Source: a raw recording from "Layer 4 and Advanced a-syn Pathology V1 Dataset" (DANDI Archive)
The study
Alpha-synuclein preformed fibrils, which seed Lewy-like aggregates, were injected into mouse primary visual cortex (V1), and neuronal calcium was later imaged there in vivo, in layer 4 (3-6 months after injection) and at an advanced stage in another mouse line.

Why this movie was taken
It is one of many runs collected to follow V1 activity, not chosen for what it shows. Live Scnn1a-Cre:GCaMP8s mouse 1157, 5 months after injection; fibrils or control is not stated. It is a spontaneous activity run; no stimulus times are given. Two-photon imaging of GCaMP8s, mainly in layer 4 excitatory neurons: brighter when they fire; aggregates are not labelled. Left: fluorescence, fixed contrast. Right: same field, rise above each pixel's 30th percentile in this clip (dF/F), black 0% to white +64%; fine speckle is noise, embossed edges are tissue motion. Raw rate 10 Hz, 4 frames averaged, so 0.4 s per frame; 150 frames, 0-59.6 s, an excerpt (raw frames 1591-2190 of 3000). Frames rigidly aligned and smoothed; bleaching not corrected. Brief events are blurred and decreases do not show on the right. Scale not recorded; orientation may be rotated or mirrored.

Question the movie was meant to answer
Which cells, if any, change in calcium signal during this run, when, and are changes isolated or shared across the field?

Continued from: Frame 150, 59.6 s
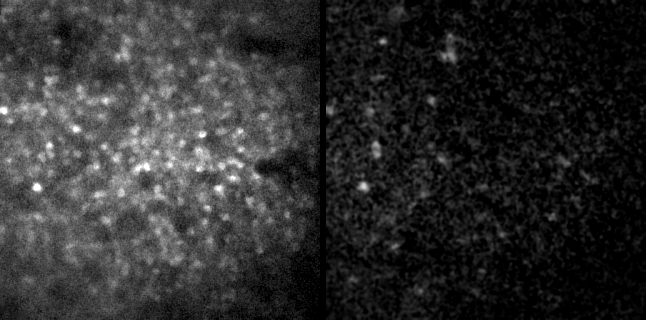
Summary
Layer 4 excitatory neurons receive thalamic input and excite one another, while inhibition normally keeps their firing sparse. Spikes admit calcium, which brightens GCaMP8s until it is cleared. V1 was sparse for the first 20 s, with about three raised cells on average and essentially one strong neuron near 14 s. About twenty cells rose at 22 s. From 28 to 43 s the network was in a much more active phase, averaging about twenty raised cells and reaching about thirty near 32.8 s and thirty-five at 37.2 s. Many strong cells then faded together, leaving near quiet at 42.8 s. A weaker bout followed at 46-49 s, with many onsets at 48.0 s, before the field became sparse again. Within bouts some cells rose in the same 0.4 s frame, but neighbours often stayed silent and offsets differed. This fits shared, slowly varying drive that selects some cells, followed by individual spiking and clearance. Broad rises tended to accompany the busier periods; inactive cells gained only about half as much contrast as the field, so diffuse fluorescence, probably partly neuropil, contributes alongside brightness fluctuation and brief motion. Fibril seeding raised spontaneous activity and synchrony in layer 2/3 of somatosensory cortex nine months after striatal injection (PMC8643497), but treatment is unstated here, so nothing can be assigned to alpha-synuclein.

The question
The movie largely answers it. Of the order of a hundred positions show brief or sustained rises. Some are isolated: one soma is nearly alone at 12-16 s and again at 57 s. Many others are shared: the peak of about thirty-five raised cells at 37.2 s exceeds what shifting each cell's activity randomly in time produces (at most about twenty-two), and onsets cluster at 22.0, 32.0 and 48.0 s. The sharing is partial, since most cells in the field do not join, and there is no unison burst of the whole field. The pattern of inactive cells stays the same throughout, so a slow focal shift does not explain the active phase; brief motion at 21.2-21.6 s, around 32 s and at 46-47 s does limit single frames. The source of the shared drive is not seen. Timing finer than 0.4 s, decreases and weak events cannot be judged.

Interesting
1. One neuron dominates repeatedly, at 12-20, 26-31, 44 and 57-60 s, yet drops out at 33-43 s, when most others are active. It could be an excitable cell suppressed by the broader event, or one driven by a different input. The pattern is clear, the cause is not; test by tracking cells across all 3000 frames, comparing this cell's activity with the population's, and imaging nearby inhibitory neurons.

2. Several somata near the vessel notch stay bright throughout, with little dF/F. They could express more indicator or hold high resting calcium, perhaps from stress. A whole-clip baseline can also hide steady activity. The pattern is clear but the cause is not; test with a calcium-insensitive reference or lifetime imaging, then phospho-synuclein staining of the same cells.

3. One neuron far from the notch brightens with local haze at 28.8 and 34.0 s, and a cluster occupies its place at 59.6 s. Its own processes or co-active neighbours could cause this. Low to moderate confidence; test with multi-plane imaging and sparse soma-targeted GCaMP.

